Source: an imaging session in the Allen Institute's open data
# Layer 5 of a running mouse answers slow motion with a burst and fast motion with a slow build-up

One might expect a faster stimulus to get a faster answer. The output cells of this mouse's primary visual cortex did the opposite. When bold stripes drifted slowly, the population reached half its peak activity in about a tenth of a second. When the same stripes drifted eight times faster, it took a full second, but finished the trial more active than it did for the slow ones.

Averages hid much else. A quarter of the cells driven by slow stripes preferred faint ones and nearly fell silent for bold ones. An overlapping group fired in the gaps between stimuli, and the layer was about as active facing a blank screen as facing a strong pattern. Vision mostly changed which cells were active, and when. All this took place in a mouse that ran about 1.9 km during the hour and almost never stopped.

## The cells and the experiment

Layer 5 pyramidal neurons carry the results of cortical processing to other cortical areas, the striatum, the thalamus and the superior colliculus. Their cell bodies lie deep, and each sends a long dendrite towards the surface, where many end in a tuft in layer 1. In this four-month-old female, the Rbp4 driver line placed the calcium indicator GCaMP6f in these neurons, without distinguishing their projection targets.

The Allen Institute imaged a patch 400 µm across, about 9.5 times a second, at four depths in layer 1 (20–35 µm) and four deep ones (280–370 µm). The deep planes held 133 distinct active cells, all but one at 314–370 µm, probably the upper part of layer 5. Layer 1 gave only a diffuse glow from many fine branches, mixed with some signal leaking from the deep planes. Activity is given here as the percentage by which fluorescence exceeds its resting level.

The mouse had no task. It saw striped gratings drift in eight directions, each for two seconds, with one second of grey between. One kind of block varied contrast from 5% to 80% at a drift rate of one cycle per second (1 Hz). The other varied the rate from 1 to 15 Hz at 80% contrast. Both were repeated after six minutes of grey screen, giving 1,120 trials, 26 of them blank.

The standard result held. Gratings drove 105 of the 133 cells, meaning that activity depended reliably on the stimulus and the best grating raised fluorescence by more than 10%. These cells were sharply tuned for orientation, and 77 responded at least twice as strongly to one direction as to its opposite (about 60 when tested on separate trials).

## 1. Fast motion recruits the population slowly

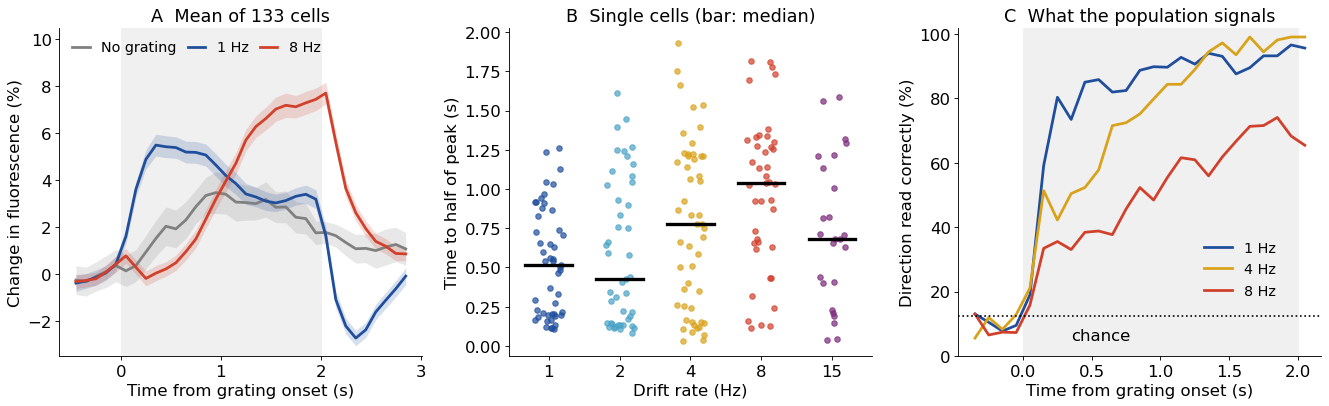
Bold gratings at 1 Hz brought the population to half its peak in 0.11 s, and those at 8 Hz in 1.04 s (panel A; grey shading marks the stimulus, coloured bands the standard error). Between 0.2 and 0.6 s after onset, mean fluorescence had risen by 5.3% for the slow grating and 0.1% for the fast one. By the last half second the order had reversed, to 3.2% against 7.2%, although in inferred spiking the slow grating's opening burst remained the higher peak. Activity also rose by about 3% when no grating came, so for most of its first second the fast grating held the layer below its level on blank trials.

Single cells showed a smaller gap, with median half-rise times of 0.52 s at 1 Hz and 1.04 s at 8 Hz (panel B). Part of the delay came from which cells responded, since those preferring 4 or 8 Hz were late risers. Part arose within cells: the 23 that answered both rates took 0.54 s at 1 Hz and 0.92 s at 8 Hz. Of 66 cells active both early and late in a trial, 49 shifted their tuning towards faster rates as the grating went on. The rule had limits. Cells answering both 1 and 4 Hz were not reliably later at 4 Hz, and the delay grew no further between 8 and 15 Hz. The prompt burst also needed contrast, since slow gratings of 20% or less barely produced one.

The message about fast motion began early but sharpened slowly (panel C). A quarter of a second after onset, the population identified the direction of a 1 Hz grating on 80% of held-out trials, where chance is 12.5%. It managed 42% at 4 Hz and 36% at 8 Hz. Near the end of the stimulus the three figures were 93%, 98% and 74%.

A sluggish indicator cannot be the whole explanation, because the same indicator reported slow gratings promptly, and spiking inferred from it also built up late at 8 Hz. The delay was the same in both blocks and at high and low running speeds. It persisted without the cells that gratings suppress (0.13 against 0.96 s). The layer 1 glow, though not an independent witness, shared it (0.13 against 0.78 s).

Fast gratings did reach the cortex promptly. The mesh of dendrites and axons around the cells brightened slightly within 0.1 s, as early as it did for slow gratings, but then fell back to its starting level before climbing. My guess is that fast motion first recruits inhibition, which gives way over the next second. In layer 2/3, many pyramidal cells gain strength over ten seconds of a slow grating, under the control of parvalbumin and somatostatin interneurons (Heintz and colleagues, Nature Communications, 2022). A slow change inherited from the retina or thalamus would also fit. Either way, a half-second stimulus would have made this population look far less sensitive to fast motion than it was.

## 2. Faint and bold gratings use different cells

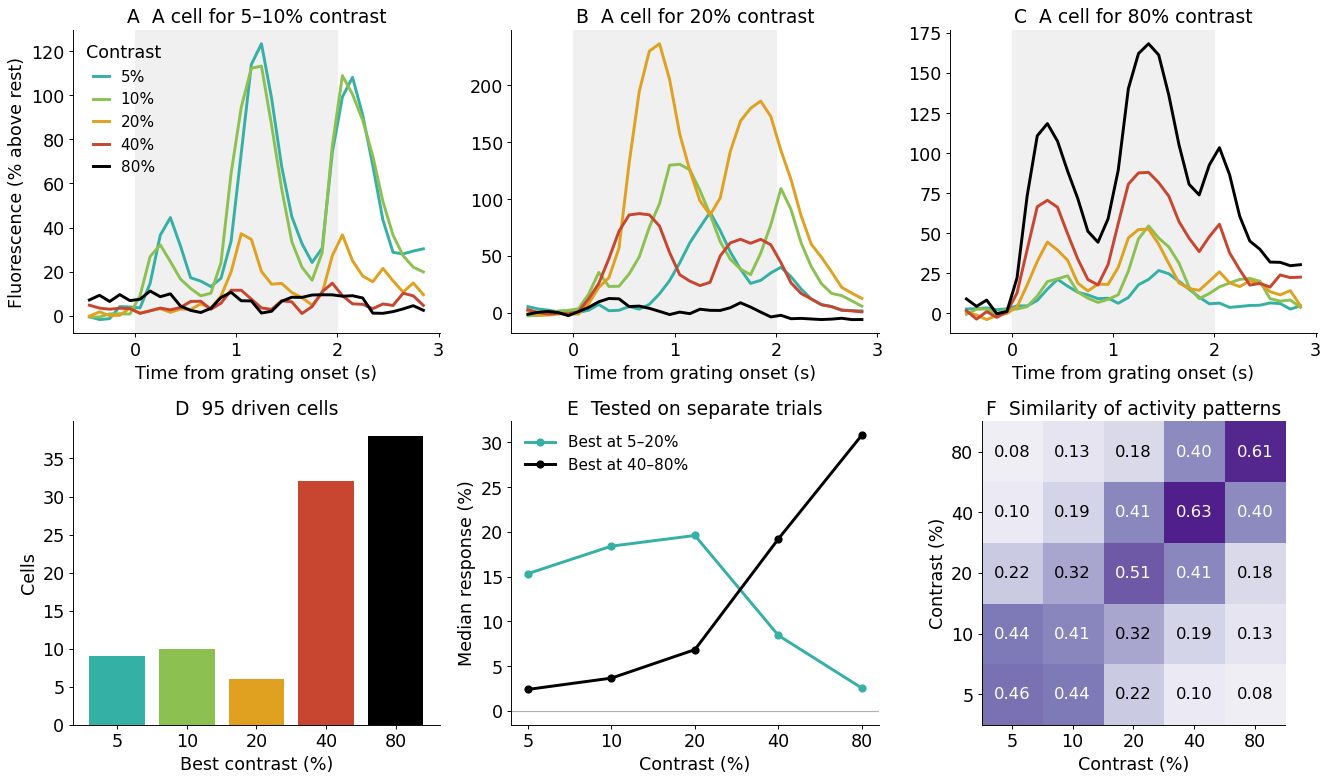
Of 95 cells driven in the contrast blocks, 25 responded best at 20% contrast or less, and 19 of those at 5% or 10% (panels A to D). Strong gratings nearly silenced them. On trials separate from those that identified such cells, their median response was 15–20% at the three low contrasts and 2.5% at 80% contrast (panel E). Seventeen showed a significant fall individually. The fall remained without any correction for surrounding fluorescence, and on trials when the mouse held its speed.

Most were responding to the stripes themselves. Seventeen of the 25 were tuned for direction at their favoured contrast, and as many pulsed in step with the passing bars. Their dislike of contrast was not absolute, since 15 responded to some bold grating in the other blocks, usually one drifting at 4 Hz or faster.

Raising contrast therefore largely replaced one pattern of activity with another. With every cell weighted equally, the patterns evoked by the same direction at 5% and 80% contrast correlated at only 0.08, against 0.46 and 0.61 for repeats at each contrast (panel F). At 5% contrast, mean activity matched that on blank trials (8.7% against 8.6%), yet the population revealed the direction on 73% of held-out trials. The layer 1 glow, which pools many cells, simply rose with contrast and levelled off.

This was unexpected for the layer. Using the same mouse line and similar gratings, though different criteria, Millman and colleagues (eLife, 2020) found almost exclusively high-contrast cells in layer 5, whereas layer 2/3 held many low-contrast cells. They also found that somatostatin interneurons respond at high contrast, whereas VIP interneurons, which inhibit them, respond at low contrast. Somatostatin cells could thus be what shuts off the faint-grating cells here, and constant running may have made those cells easier to see. One detail differs: their low-contrast cells in layer 2/3 leaned towards front-to-back motion, and only 2 of these 25 preferred that direction.

## 3. Some cells fire in the gaps

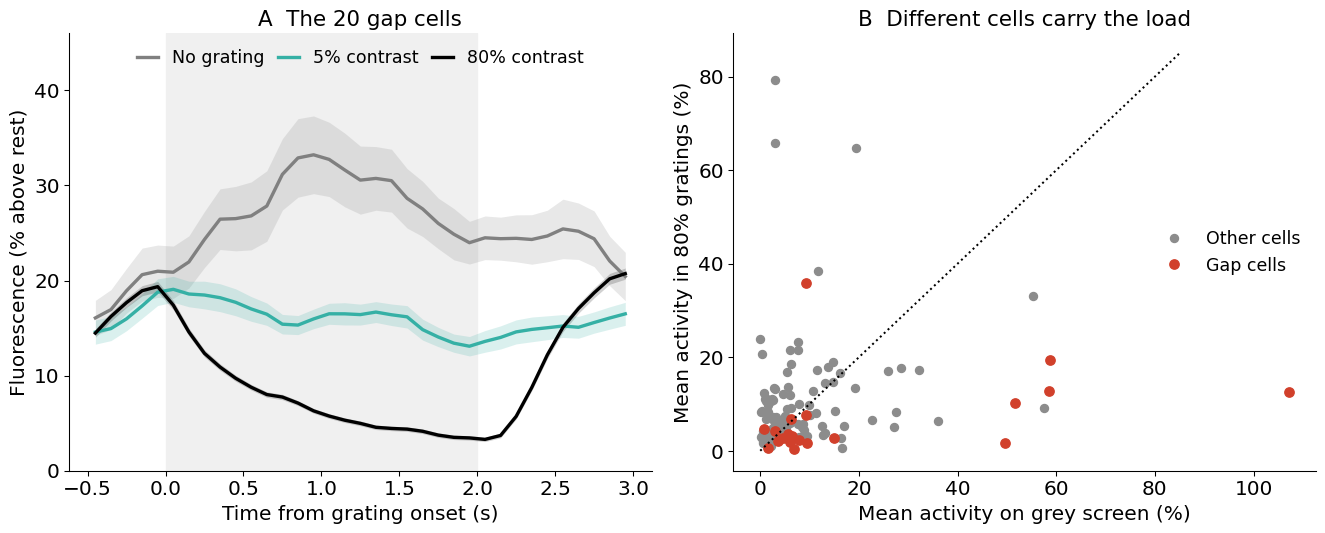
Twenty cells, 15% of the population, were reliably more active after a bold grating than during it. I will call them gap cells; about a third were also faint-grating cells. Their mean fluorescence sank to 4% by the end of the grating and recovered to 20% within a second of its disappearance (panel A). When a blank trial left the screen grey, it stood at 26%. Even a 5% grating held it to 15%. Three very active cells supply two thirds of the blank-trial figure, and the median gap cell recovered more modestly, from 1.5% to 9%. Still, the 12 gap cells identifiable from the first half of the session behaved much the same way in the second.

Their recovery grew with the contrast just removed. Some simply resumed firing, while others overshot their usual level on grey in a burst that peaked 0.5 to 1 s after the grating ended. They also cared about what had ended. Some rebounded mainly after slow gratings and others after fast ones, and that bias repeated between blocks (correlation 0.79).

The likely mechanism is release from inhibition recruited by the grating, perhaps helped by the rebound currents that many layer 5 neurons possess. Some cells may instead be excited by the stimulus ending. In either case, the second between gratings is an active period for this layer.

## 4. A grey screen keeps the layer busy, through other cells

Mean fluorescence was 9.8% during the six minutes of grey and 9.5% during bold gratings of all drift rates. Inferred spiking was about a fifth higher with these gratings, and about 40% higher for the bold, slow ones of the contrast blocks. The larger change was in which cells did the work (panel B above). The 13 cells most active on grey supplied 47% of the population's signal there, but only 13% during bold gratings. A cell's activity in one condition predicted its activity in the other poorly, with a rank correlation of 0.30, against about 0.8 between two halves of the same condition. Restricting the comparison to fast running changed nothing. The handover needed contrast, since 5% gratings left the grey-screen ranking largely intact (0.65).

Spontaneous activity carried only a faint trace of visual tuning. Pairs of cells were weakly correlated on grey, at 0.036 on average, and the most similarly tuned pairs reached 0.057. Across pairs, coupling on grey barely tracked similarity of tuning (correlation 0.07, though above chance). It better tracked which cells fluctuated together over repeats of one grating (0.21, or 0.15 after allowing for speed and shared background). The cells probably share non-visual inputs that continue whatever is on the screen, and that group them differently from their visual inputs.

## 5. The previous grating shifts the background but does not tire the cells

A cell's response was not weakened by having just seen the same direction. It was 1.06 times its usual size (95% interval 0.98 to 1.14). When the preceding grating was also of high contrast, the ratio was 1.15, although lingering calcium may explain part of that. Neither the previous contrast nor the previous drift rate consistently changed the response to a preferred grating.

What carried over, briefly, was the balance between cell groups. Just before the next stimulus, gap cells stood at 25% if the last grating had been at 80% contrast and 15% if it had been the faintest. Three cells with unusually slow calcium signals made nearly all of that difference, although inferred spiking in the remaining gap cells was also about twice as high after the bold grating. The other cells went the opposite way, at 3.5% against 5.1%. About two thirds of them were lower, chiefly those that the bold grating had already quietened. By the second half of the next grating, neither group's inferred spiking differed reliably. A plausible reading is that the suppression caused by a strong stimulus briefly outlasts it, and that a well-matched grating easily overcomes it.

## 6. Preferences last, while response strength wanders

Across the 34 minutes between contrast blocks, 72 of 95 cells kept their preferred orientation and 58 their exact direction. Trial-to-trial noise alone, judged from alternate trials, would have left 78 and 71. Between the drift-rate blocks, 63 of 87 kept their direction, exactly as noise predicted. Cells also kept their place on the contrast scale (rank correlation 0.82).

Strength was less constant. Thirty-six of the 95 cells changed their response more than twofold, 22 upwards and 14 downwards, about double the number expected from noise. Responses to 5–10% gratings were 46% larger in the second contrast block, whereas those to 40–80% gratings grew by only 5%. The mouse was running faster by then, but speed on individual trials did not explain the gain. The direction of the faintest grating was, if anything, easier to read within the second block (about 70% of trials against 60%), though the trials were too few to be sure.

Fixed connections probably set what each cell prefers, while a slowly changing state sets how readily it crosses threshold. That would matter most for weak inputs. Slight movement of the tissue may add to the changes in single cells.

## 7. The mouse brakes hardest for bold, slow, horizontal motion

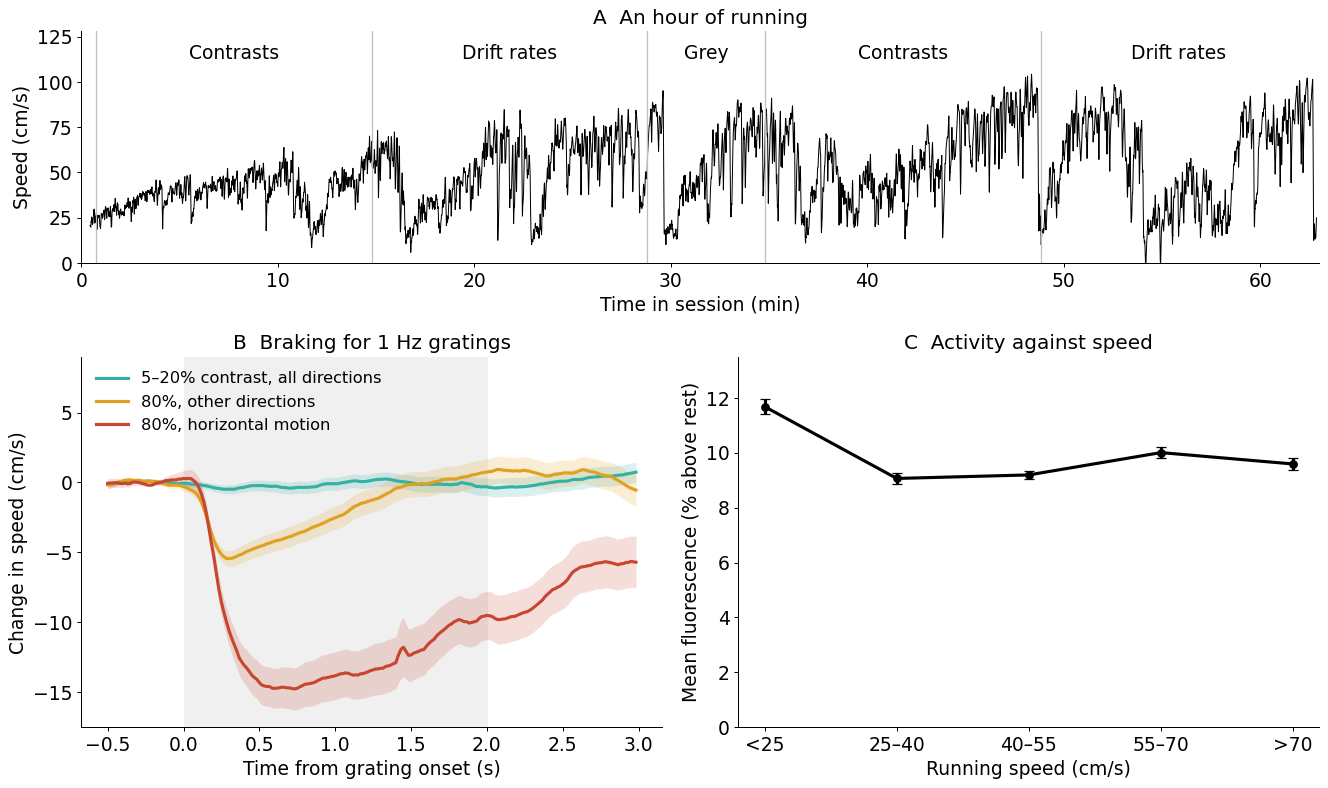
The mouse was moving for 99.7% of the session, at a median of 48 cm/s (panel A). Although nothing was asked of it, it reacted to bold, slow gratings moving horizontally (panel B). It slowed on 54 of 56 such trials, by an average of 14 cm/s from about 55, starting within roughly 0.15 s. Front-to-back motion cost it 18 cm/s and back-to-front motion 10. The braking did not habituate, removing 25%, 18%, 36% and 23% of speed in the four successive blocks. Faster or fainter horizontal motion cost only 4 to 5 cm/s, about as much as a blank trial, and faint gratings averaged over all directions cost almost nothing. For bold, slow gratings in other directions, context mattered. They cost 7.5 cm/s when they stood out among fainter gratings, but less than 1 cm/s in the blocks where every grating was bold.

Across the 72 gratings, those that evoked a larger early burst in layer 5 also caused more braking (correlation 0.57, or 0.32 without two very responsive cells that favoured horizontal motion). Braking was not needed for the burst, which was smaller but just as prompt when the mouse kept its pace. The evidence that these cells cause braking is weak, however. Over repeats of the same bold, slow grating, the size of their burst barely predicted the slowing (correlation 0.1 to 0.2), and the surrounding mesh did only a little better (0.23). My guess is that cortex and a subcortical reflex, perhaps through the superior colliculus, respond in parallel to the same salient onset.

Running is known to amplify visual responses, but running faster added nothing here. Activity was nearly flat from 25 to beyond 70 cm/s, and higher in the slowest spells, at 11.7% against 9.4% (panel C). Even that rise may be partly optical, since patches without cellular activity brightened too. Any boost from locomotion was probably already at its ceiling.

## What this adds up to

In this patch of layer 5, a faint grating added its own tuned cells to those already busy on grey, and a bold grating handed the work to a largely different set. Total activity changed much less than its distribution among cells. Bold, slow motion was reported in a prompt burst and fast motion in a gradual build-up. Inhibition that grows with contrast and fades during fast motion could produce most of this, but no interneuron was recorded, so that remains a hypothesis. These are measurements from one mouse in one hour, without measurements of its pupil or eye movements. Because it never rested, they cannot show which features belong to layer 5 in general and which to layer 5 on the run.

